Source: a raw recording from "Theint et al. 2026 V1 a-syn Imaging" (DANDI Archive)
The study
Lewy body dementias involve alpha-synuclein aggregates in cortical neurons and impaired visual perception. Thy1-jRGECO1a mice were injected in primary visual cortex (V1) with alpha-synuclein pre-formed fibrils, which seed aggregates, or a control solution, then imaged awake through a cranial window over the following months.

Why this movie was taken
It is one of many recordings collected to compare spontaneous and visually evoked activity. Mouse 432, awake and head-fixed, was imaged by two-photon microscopy in upper-layer V1, 98 µm deep, 4 months after injection; which injection it received is not stated. Left: fluorescence of the red calcium indicator jRGECO1a, which brightens when neurons and their processes fire; aggregates are not reported. Right: dF/F of the same field against each pixel's 30th percentile in this clip, black 0%, white +94%; faint flickering grain is photon noise. By protocol, gratings drifting in one of 8 directions were shown to the opposite eye for 1 s, with 3 s of gray between; onsets and directions are not in the file. The clip is 0-59.6 s of a longer recording, 150 frames, each averaging 4 raw frames (10 Hz), so about 0.4 s apart. Pixels 1.1 µm. Frames were rigidly aligned; motion in depth remains.

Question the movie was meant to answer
Which neurons and processes in this V1 field change their calcium signal while gratings are shown, when, and by how much?

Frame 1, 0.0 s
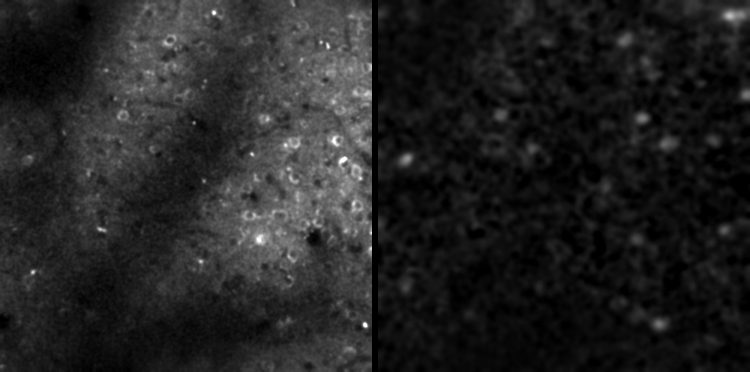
This is a sheet of upper-layer V1 in an awake mouse, where Thy1-driven jRGECO1a labels mainly excitatory pyramidal neurons. Many somata appear as rings because the indicator fills the cytoplasm and is largely kept out of the nucleus; the diffuse glow between them is neuropil, the mesh of dendrites and axons. The broad dark bands are probably shadows of overlying blood vessels, so silence there is weak evidence of inactivity.

When a neuron spikes, voltage-gated channels admit calcium, jRGECO1a binds it and brightens, then fades over several hundred milliseconds as calcium is cleared. In healthy V1, a drifting grating recruits the subset of cells tuned to its direction. The experiment asks whether such responses, and spontaneous firing, change after alpha-synuclein seeding; this animal's treatment is unknown.

At this moment the network is sparsely active. About a dozen scattered, roughly soma-sized spots sit above their own baselines, the strongest near the upper edge, while the neuropil between them stays near zero, arguing against a field-wide volley. Bright resting fluorescence is not itself activity: several of the brightest cells and puncta show little dF/F. One frame cannot say whether these signals are rising or decaying, or whether a grating is on.

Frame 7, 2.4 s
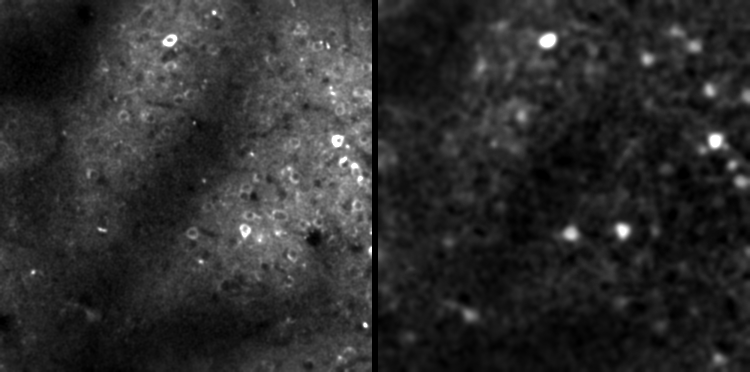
Two different groups of neurons fire in turn, the second much larger than the first. At 0.4 s about half a dozen scattered somata brighten, and most fade toward baseline by about 1.2 s, which fits brief spiking followed by calcium clearance. The field is then quieter until 2.4 s, when about a dozen cells switch on together. One soma near the upper edge and one low in the bright right-hand tissue rise from near baseline within a single 0.4 s step and reach the top of the scale, about 94% or more; a neighbour of the lower cell rises less.

A right-hand neuron behaves differently: it has been intermittently raised since 0.8 s and now peaks, suggesting repeated spikes whose calcium adds up. A soma under the lower-left shadow, with a process attached, also signals repeatedly, so activity there is detectable.

Neuropil rises from about 6% to 10% above baseline, reaching about 13% in the upper tissue, so many fine processes share this volley. It could be a grating response or spontaneous; a depth shift alone would less readily explain such cell-selective jumps, and compact unresponsive puncta keep their brightness.

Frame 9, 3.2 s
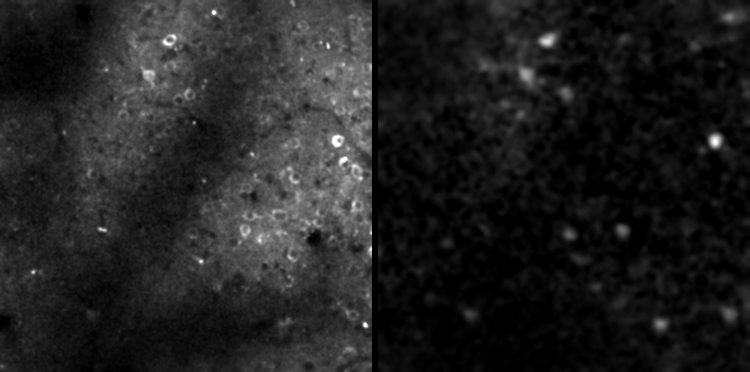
The joint firing at 2.4 s is ending, and its cells switch off at different rates. The cell low in the right-hand tissue drops to roughly half its peak by 2.8 s, and its neighbour also fades, as expected when spiking stops and calcium is cleared. The upper-edge soma and the right-hand neuron are still at the top of the scale at 2.8 s and fall only partly by 3.2 s. They probably fired longer bursts, although display saturation may hide an earlier decline. Neuropil has already dimmed by 2.8 s, so the wider input appears to have been brief.

At 3.2 s a few other neurons switch on: a soma just below the upper-edge cell, with a faint process, a weaker cell beside it, and two near the lower right. The soma's new brightness in the raw fluorescence supports a real transient. This late, sparse recruitment could be spontaneous firing or a delayed visual response; a single episode cannot separate them.

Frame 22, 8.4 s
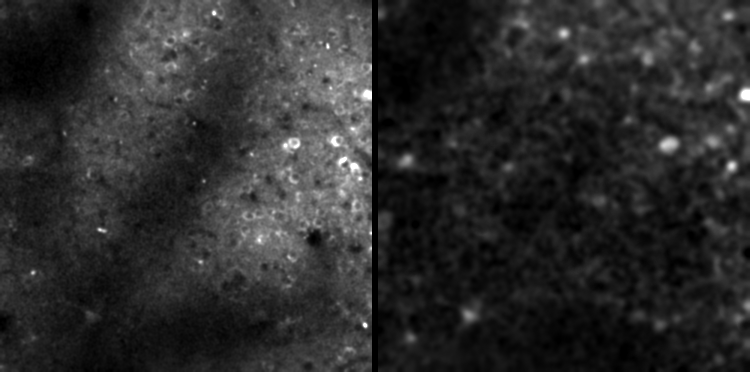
The network passes activity to other neurons, nearly falls silent, then is recruited again more widely. At 4.8 s, two neurons near the upper-edge cell and one at the far lower left fire strongly, but all three are near baseline by 5.6 s. The right-hand neuron declines more slowly, remaining raised at 5.6 s and gone by 6.8 s, which suggests continued spiking beyond the shared episode.

After the lull, a right-hand soma begins to rise at 7.6 s and is much brighter at 8.4 s, when a right-edge neuron reaches the top of the scale. The shadowed lower-left cell also strengthens. Neuropil now brightens across the upper tissue, especially on the right, consistent with shared synaptic input or axonal firing, though slight depth motion could contribute.

This surge comes about 6 s after the one at 2.4 s. With gratings every 4 s, both are unlikely to be simple onset responses; at least one is probably spontaneous or linked to behavioural state.

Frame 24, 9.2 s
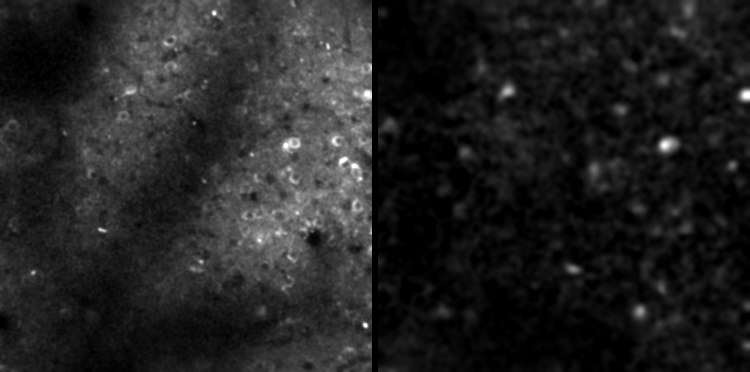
The shared surge is ending, while two cells stay strongly raised. Neuropil in the upper tissue dims in steps and is near baseline by 9.2 s, and the shadowed lower-left cell fades with it. The right-edge neuron stays at the top of the scale, though display saturation could hide a decline. The right-hand signal also holds and its peak shifts toward one side, where a compact bright body adjoins a ring-shaped soma; the "soma" noted at 8.4 s may therefore be two cells. Continued spiking would keep calcium high there.

At 9.2 s other cells appear, most clearly one with a process in the upper-left tissue and two in the lower tissue. Some probably fired, but several rings and processes appear or vanish together in the raw fluorescence, which suggests the plane shifted in depth. That makes these onsets, the lower-left loss and part of the neuropil change weaker evidence of activity.

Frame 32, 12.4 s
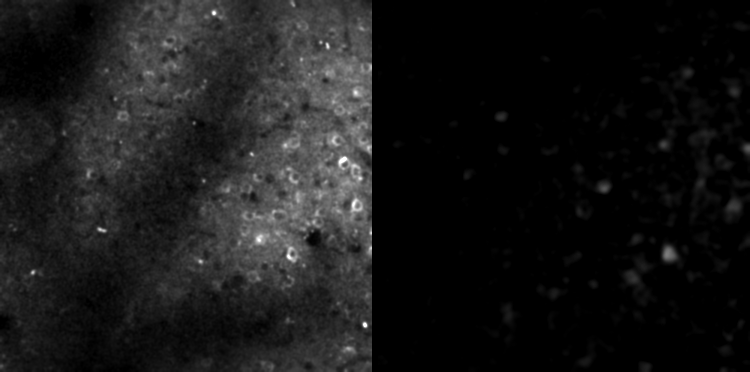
The network hands activity from cell to cell rather than firing one shared volley. The right-edge neuron drops sharply by 9.6 s and is at baseline by 10.4 s. The compact body in the right-hand pair weakens at 9.6 s, then brightens again to the top of the scale at 10.0 s and stays there through 10.4 s as its ring-shaped neighbour fades, which supports two separate cells and suggests renewed spiking.

At 10.4 s two other right-side neurons are strongly raised, one after climbing from 9.6 s; both are faint by 11.2 s. An upper-left soma instead builds over 0.8 s to peak at 11.2 s, probably through successive spikes, then is almost gone by 12.0 s. A central soma replaces it and has already dimmed by 12.4 s.

This staggered order, with little neuropil recruitment, looks more like sparse spontaneous firing than one grating onset, though differently delayed visual responses remain possible. At 12.4 s a lower-right ring brightens to about 45% while neuropil falls below baseline. Other rings sharpen in the raw fluorescence, but compact unresponsive puncta keep their brightness, so the network is probably going quiet and resting rings simply stand out against dimmer neuropil; a depth shift is less likely.

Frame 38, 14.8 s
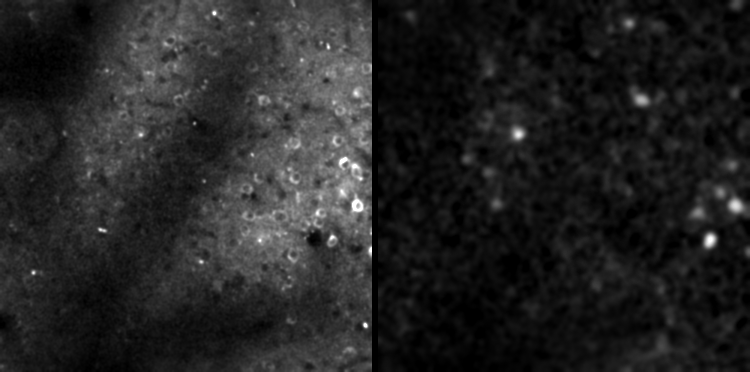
After a near-silent spell, neurons fire one after another and then a wider group joins. The lower-right ring cell loses its signal by 13.2 s, when little else is active. At 13.6 s a right-edge neuron jumps from baseline to the top of the scale and a few others rise weakly; it stays high through 14.0 s, probably with continued spiking, and is almost gone by 14.8 s. An upper-right cell flashes at 14.4 s and fades by the next frame.

The neuron beside the dark, vessel-like spot climbs from 14.0 s to the top of the scale at 14.8 s, a build-up that suggests successive spikes. At 14.8 s its right-hand neighbour, an upper cell and a compact upper-left body also brighten, with weak neuropil signal across much of the field. This could be shared input, but rings appearing and fading elsewhere in the raw fluorescence suggest a depth shift contributes. The recruitment comes 12.4 s after that at 2.4 s, close to three grating cycles, so a visual response remains possible but unproven.

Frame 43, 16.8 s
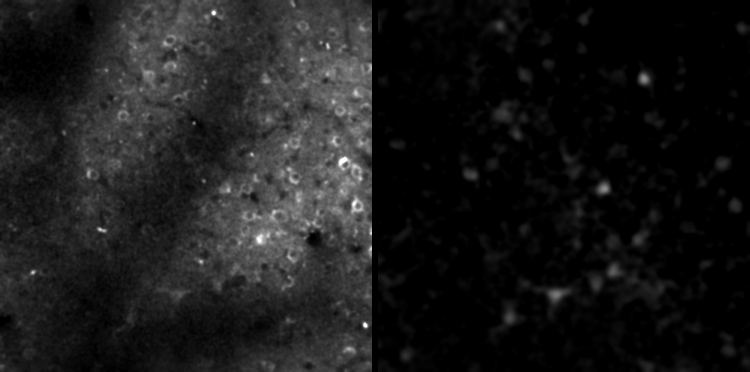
The recruited somata switch off cell by cell after 14.8 s while the wider input is still building. The neuron beside the vessel-like spot falls to about half its peak by 15.2 s, then declines slowly through 16.0 s. Its right-hand neighbour stays strong at 15.2 s but is near baseline at 15.6 s; its ring remains visible in raw fluorescence, supporting a real calcium decline.

Other neurons then take over. At 15.6 s two right-hand cells peak, one after a smaller rise at 15.2 s, along with a lower-left pair. Neuropil is highest at this moment, about 7% above baseline and in every part of the field, so processes are still being driven, locally or by inputs, after the first somata have stopped. Both neuropil and these cells fade by 16.4 s.

At 16.4-16.8 s neuropil sinks to or below baseline. Upper-left rings and a branching, process-bearing structure low in the tissue emerge while the ring beside the vessel-like spot is lost. Compact unresponsive puncta hold their brightness, so any depth shift is probably small. The central soma and an upper cell rise to about 45% at 16.8 s and may have spiked, though these late gains and losses remain weaker evidence than the earlier changes.

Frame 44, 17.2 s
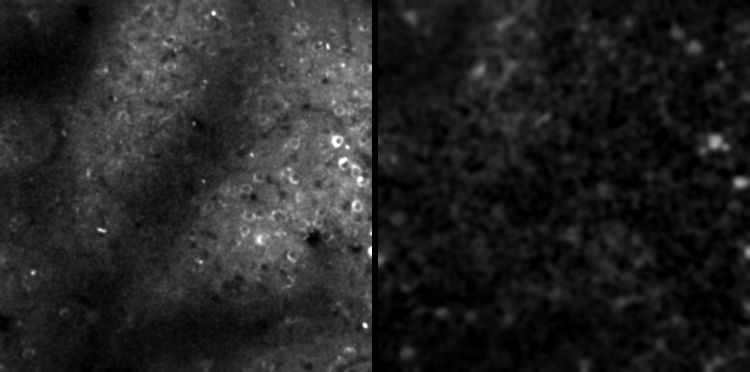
The network comes back from a short lull, and different neurons take it up. Neuropil recovers from below baseline to about 6% above it within 0.4 s, consistent with renewed shared input. The upper-left rings, the low branching structure and the upper cell that stood out at 16.8 s drop back, and the central soma's signal collapses. Compact unresponsive puncta keep their brightness, so a large depth shift is unlikely; calcium decline and a brighter neuropil that hides faint rings can explain much of this, although slight movement remains possible.

A few right-side neurons probably fire. One ring-shaped soma, near baseline at 16.8 s, rises to about 55% within 0.4 s while several nearby rings change little, which favours calcium entry over movement. A compact body beside another ring just below it and a spot at the right edge also rise.

Short process-like streaks brighten in the upper left. These could be active dendrites or axons, but may simply have entered focus. One frame does not identify a grating response.

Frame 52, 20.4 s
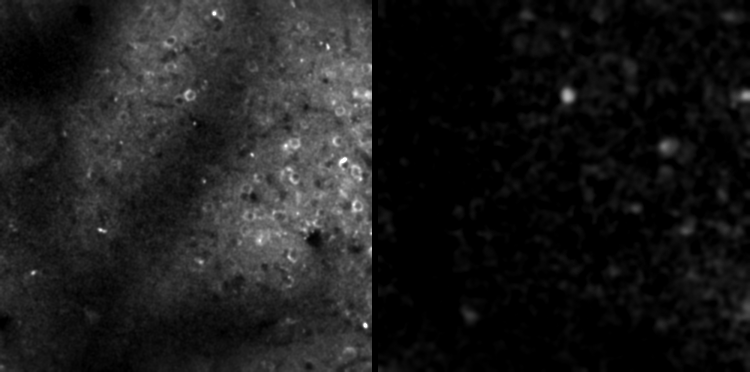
The right-side neurons carry the activity first, then a wider scatter of cells joins, and the network hands over again. The ring-shaped soma that rose at 17.2 s peaks near 17.6 s, falls by about half at 18.0 s, rises again at 18.4 s and fades by 19.2 s, so it probably fired two bursts. By 18.4 s the ring beside the compact body below it jumps to nearly 90%, and an upper-left ring brightens, joined by several smaller signals at 18.8 s. Most have fallen by 19.2 s, though the lower right-hand ring declines more slowly, through 20.0 s. All three rings remain visible but dimmer in raw fluorescence at 20.4 s, supporting real calcium decline over loss of focus.

Other right-side cells are active at 20.0 s, including one by the vessel-like spot, and most then fade. At 20.4 s an upper-central soma switches on abruptly.

The 18.4 s recruitment falls 16 s, four grating cycles, after that at 2.4 s. A grating contribution is plausible, but different cells and staggered onsets also fit spontaneous firing. The left-hand tissue darkens broadly at 20.4 s while compact puncta keep their brightness, so neuropil activity is probably ebbing there.

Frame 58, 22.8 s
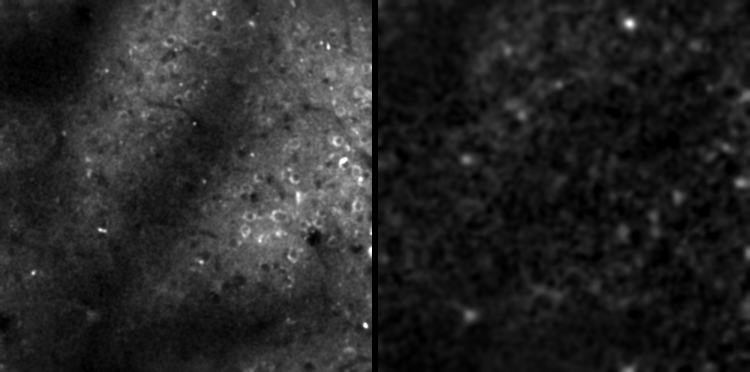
The network falls into its longest lull so far, then is weakly recruited again. The upper-central soma loses its strong signal by 20.8 s, and a fainter ring remains in the raw fluorescence there, so a brief burst that stopped is more likely than loss of focus. From 20.8 to 22.0 s fluorescence of the tissue sits about 10% below its usual level, while compact unresponsive puncta do not dim, so neuropil calcium has probably fallen rather than the light or the focus. Only small, scattered signals come and go: one cell low in the tissue is raised from 21.2 to 22.0 s, and a left-hand one peaks at 22.0 s.

Neuropil returns toward baseline at 22.4 s and reaches about 7% above it at 22.8 s, when an upper-edge cell jumps to near the top of the scale and several others, including the shadowed lower-left cell, brighten weakly. This could be shared input, about one grating cycle after the 18.4 s recruitment. Some right-side rings look fainter, as expected when the neuropil around them brightens; slight movement may add to this, and a visual response remains unproven.

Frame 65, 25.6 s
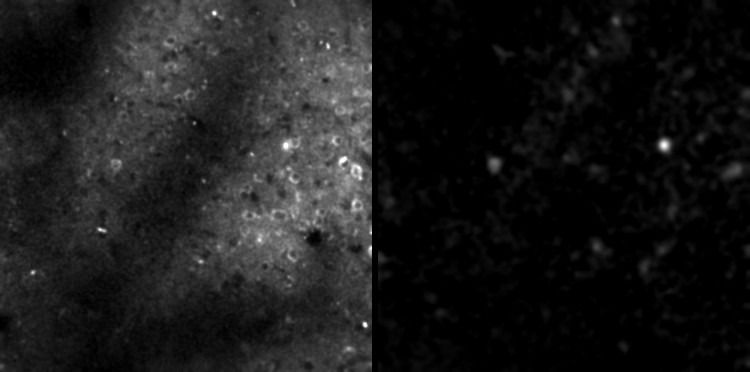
The weak recruitment at 22.8 s breaks into staggered firing, interrupted by one stronger joint event. The upper-edge cell has lost most of its signal by 23.2 s, just as a right-hand ring-shaped soma and its process brighten together. That soma is near baseline by 24.0 s, but its ring stays visible in raw fluorescence, supporting a brief burst followed by calcium clearance.

An upper-central ring cell builds from 23.6 s to the top of the scale at 24.4 s, probably through successive spikes. In the same frame a right-edge cell jumps there from about 25%, and neuropil reaches about 6%, so some input is shared. Both cells hold high at 24.8 s and have fallen sharply by 25.2 s.

The compact body beside a right-hand ring, probably the pair member active at 10.0-10.4 s, is raised from 24.4 s and strongest at 25.6 s, so continued spiking is likely. A left-hand ring cell peaks at 25.2 s and is only partly reduced by 25.6 s, when neuropil is low again.

The 24.4 s event comes only 1.6 s after that at 22.8 s, so one 4 s grating schedule cannot explain both as onset responses; at least one is probably spontaneous or a delayed response.

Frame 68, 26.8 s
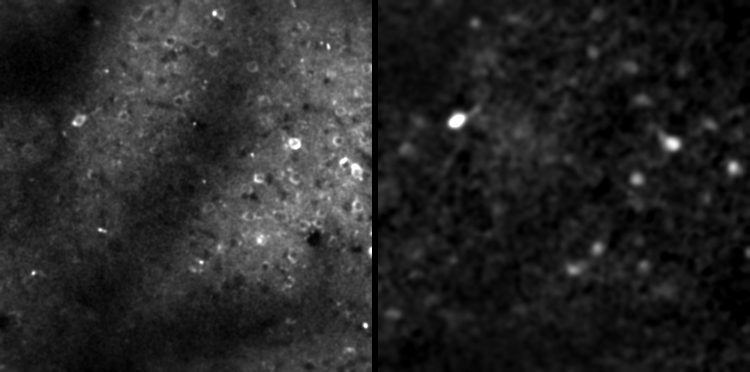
The network leaves a quiet spell with one cell's burst, then a wider group joins. The compact body in the right-hand pair weakens by 26.0 s. The left-hand ring cell is lost by then too, but its ring also leaves the raw fluorescence, so movement may contribute. At 26.4 s a neuron low in the central tissue jumps to the top of the scale, then falls to roughly half by 26.8 s, suggesting a short burst.

At 26.8 s a left-hand soma and its process light up together, and the pair's ring-shaped member takes over from the compact body. That ring was already visible but dim, favouring real calcium entry; the left soma was not, so refocusing may add to its jump. Two other right-side cells also rise, and neuropil reaches about 8% above baseline, consistent with shared input.

Recruitments near 14.8, 18.4-18.8, 22.8 and 26.8 s recur about every 4 s, which makes grating-driven input more plausible. However, the joint event at 24.4 s falls midway between two of them, and neuropil peaked at 15.6 s rather than at 14.8 s. Changing cells could reflect different directions, though spontaneous firing remains possible.

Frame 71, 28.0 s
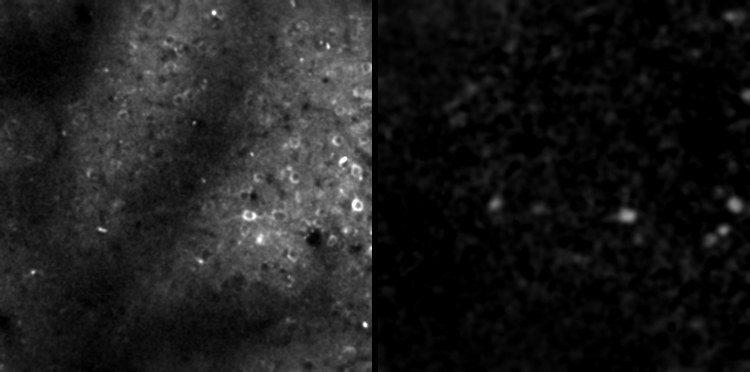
The recruitment at 26.8 s dissolves cell by cell, and a few late neurons fire as shared input ebbs. The left-hand soma steps down from the top of the scale to near baseline by 28.0 s. That gradual fall suggests calcium clearance, although its ring also leaves the raw fluorescence, so refocusing may contribute. The pair's ring-shaped member is already fading at 27.2 s, when a right-hand soma nearer the edge reaches its peak; both are near baseline by 28.0 s. Their rings stay visible, supporting a real calcium decline.

A ring-shaped soma near the right edge, below that pair, rises by 27.6 s and stays raised, as does the neighbour of the vessel-like spot, which then weakens. At 28.0 s a lower-central ring brightens with a short process. It was already visible but dimmer, so it probably spiked.

Neuropil brightens locally in the left-central tissue at 27.2 s, then falls. If a grating drove the 26.8 s recruitment, these later cells could be delayed or offset responses, but spontaneous firing fits equally well.

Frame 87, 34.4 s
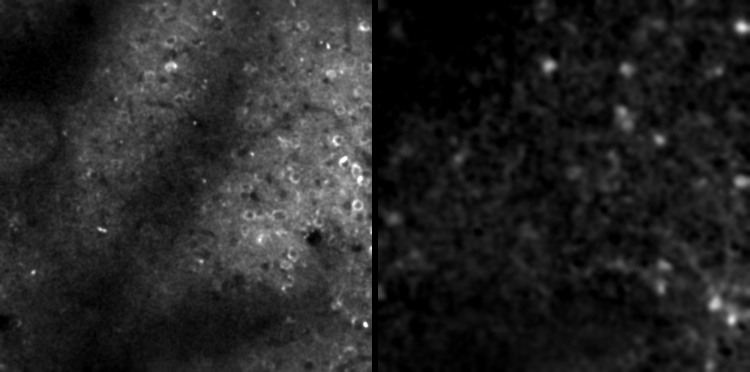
The network alternates between lulls and sparse recruitment of mostly different cells. The 28.0 s signals have largely gone by 29.2 s, with the whole field near silence at 28.8 s. A central soma then fires at 29.6 s and stays high through 30.4 s. At 30.0 s an upper-right soma reaches the top of the scale, brightening plainly in raw fluorescence, while a low cell rises and neuropil reaches about 5%; an upper-central cell peaks at 30.4 s. The lower-central ring signals again, more weakly. All are faint or gone by 31.2 s, and little fires through 32.4 s.

At 33.2 s the central soma is active again, joined by several strong right-side cells. One ring among them was visible beforehand and remains, dimmer, at 34.4 s, supporting real calcium entry and clearance.

By 34.4 s other cells have taken over, including a lower-right pair amid process-like streaks, with neuropil at about 7%, consistent with shared dendritic or axonal input. Sharper vessel-like lines leave room for a small depth shift.

The 30.0-30.4 s and 34.4 s recruitments continue the 4 s rhythm suggested earlier. The 33.2 s group comes over a second early, so at least some of this firing is probably spontaneous.

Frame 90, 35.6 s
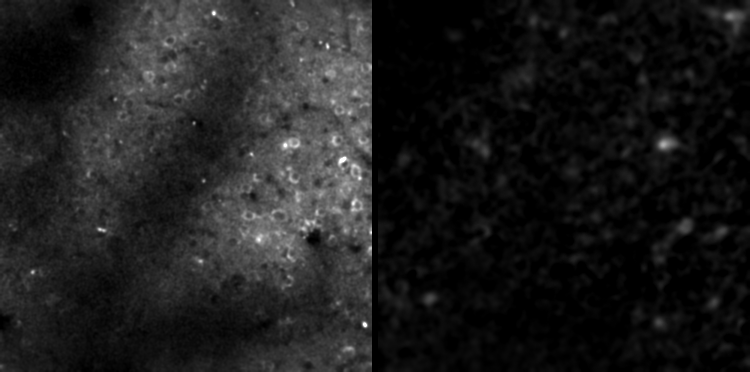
The recruitment at 34.4 s ends cell by cell, and one neuron takes up signalling late. In the lower-right pair, one cell climbs to the top of the scale at 34.8 s while its partner already fades. It then falls to about half by 35.2 s and is faint by 35.6 s, as expected when spiking stops and calcium is cleared. A right-edge ring peaks at 34.8 s and drops by 35.2 s; it stays visible but dimmer in raw fluorescence, supporting a brief late burst. The upper-left ring and the upper-right corner cell lose their strong signals within one 0.4 s step, so movement may add to their fall.

The compact body in the right-hand pair is near baseline at 34.4-34.8 s, when a separate spot several micrometres away is raised instead. It then builds to about 64% at 35.6 s as that spot is lost, suggesting spikes that begin after the shared episode rather than outlast it. Neuropil has dimmed, so wider input has probably ebbed. A branching structure beside the vessel-like spot brightens weakly, but a depth shift could have brought it into focus.

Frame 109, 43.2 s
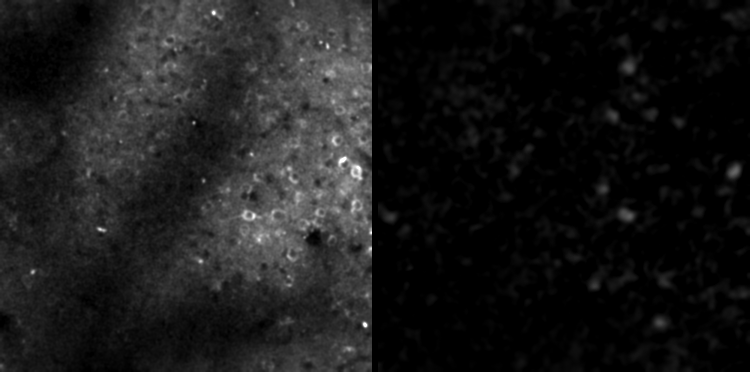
Small groups of neurons keep handing activity over. A right-edge ring cell fires strongly at 36.0 s, is still high at 36.8 s while branching processes brighten above it, and fades by 38.4 s. It rises again at 39.6 s and most strongly at 42.4 s, its ring visible throughout, so separate bursts are likely.

At 38.4 s an upper cell reaches about 75%, and at 38.8 s a soma in the left-hand shadow reaches about 93%, with neuropil up by about 4%. Both are back near 40% or lower within 0.4 s.

At 40.8 s the shadowed lower-left cell reaches the top of the scale, and a branching, process-bearing structure low in the tissue brightens, peaking at 41.2 s. Both decline over about a second and are near baseline by 42.0-42.4 s. Compact unresponsive puncta and neighbouring rings hold steady, so firing explains these better than refocusing, even though neuropil is low.

A right-hand ring fires at 41.6 s and others join at 42.0-42.4 s; that ring remains, dimmer, at 43.2 s, supporting calcium clearance. A lower-central ring, visible earlier, then begins to brighten.

The 38.8 s and 42.0-42.4 s activity falls near the suggested 4 s rhythm, but with few cells and little neuropil, so the case for grating drive is not much strengthened.

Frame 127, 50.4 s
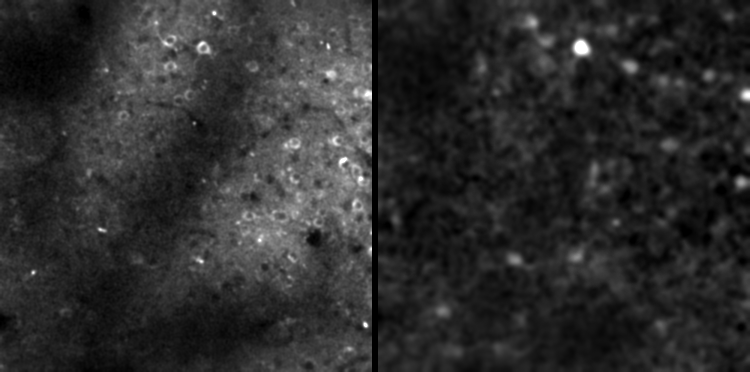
Neurons fire in a relay, fall almost silent, then join the broadest neuropil recruitment of this interval. The lower-central ring and its processes light up at 44.0 s, an upper-central ring cell and a right-edge cell at 44.4 s. A right-hand ring nears the top of the scale at 45.2 s, followed by another upper cell at 45.6-46.0 s. That ring was visible beforehand and remains, dimmer, at 46.8 s, supporting calcium entry then clearance. A lower right-edge cell stays high from 45.6 through 46.8 s, probably with continued spiking.

A left-hand ring cell fires at 48.4 s and, after near silence at 49.2 s, again at 49.6 s. An upper-edge ring follows at 50.0 s. At 50.4 s neuropil rises by about 11% across the field, consistent with shared input, as a neighbour of the 45.6 s upper cell saturates and the 44.4 s right-edge cell signals again. Upper-left rings and a process also sharpen in raw fluorescence, some on cells that had just fired, so any depth shift is probably a small contribution.

The 50.4 s recruitment fits the suggested 4 s rhythm. The 45.2-46.4 s relay begins about a second before an expected time and has little neuropil, so grating drive remains unproven.

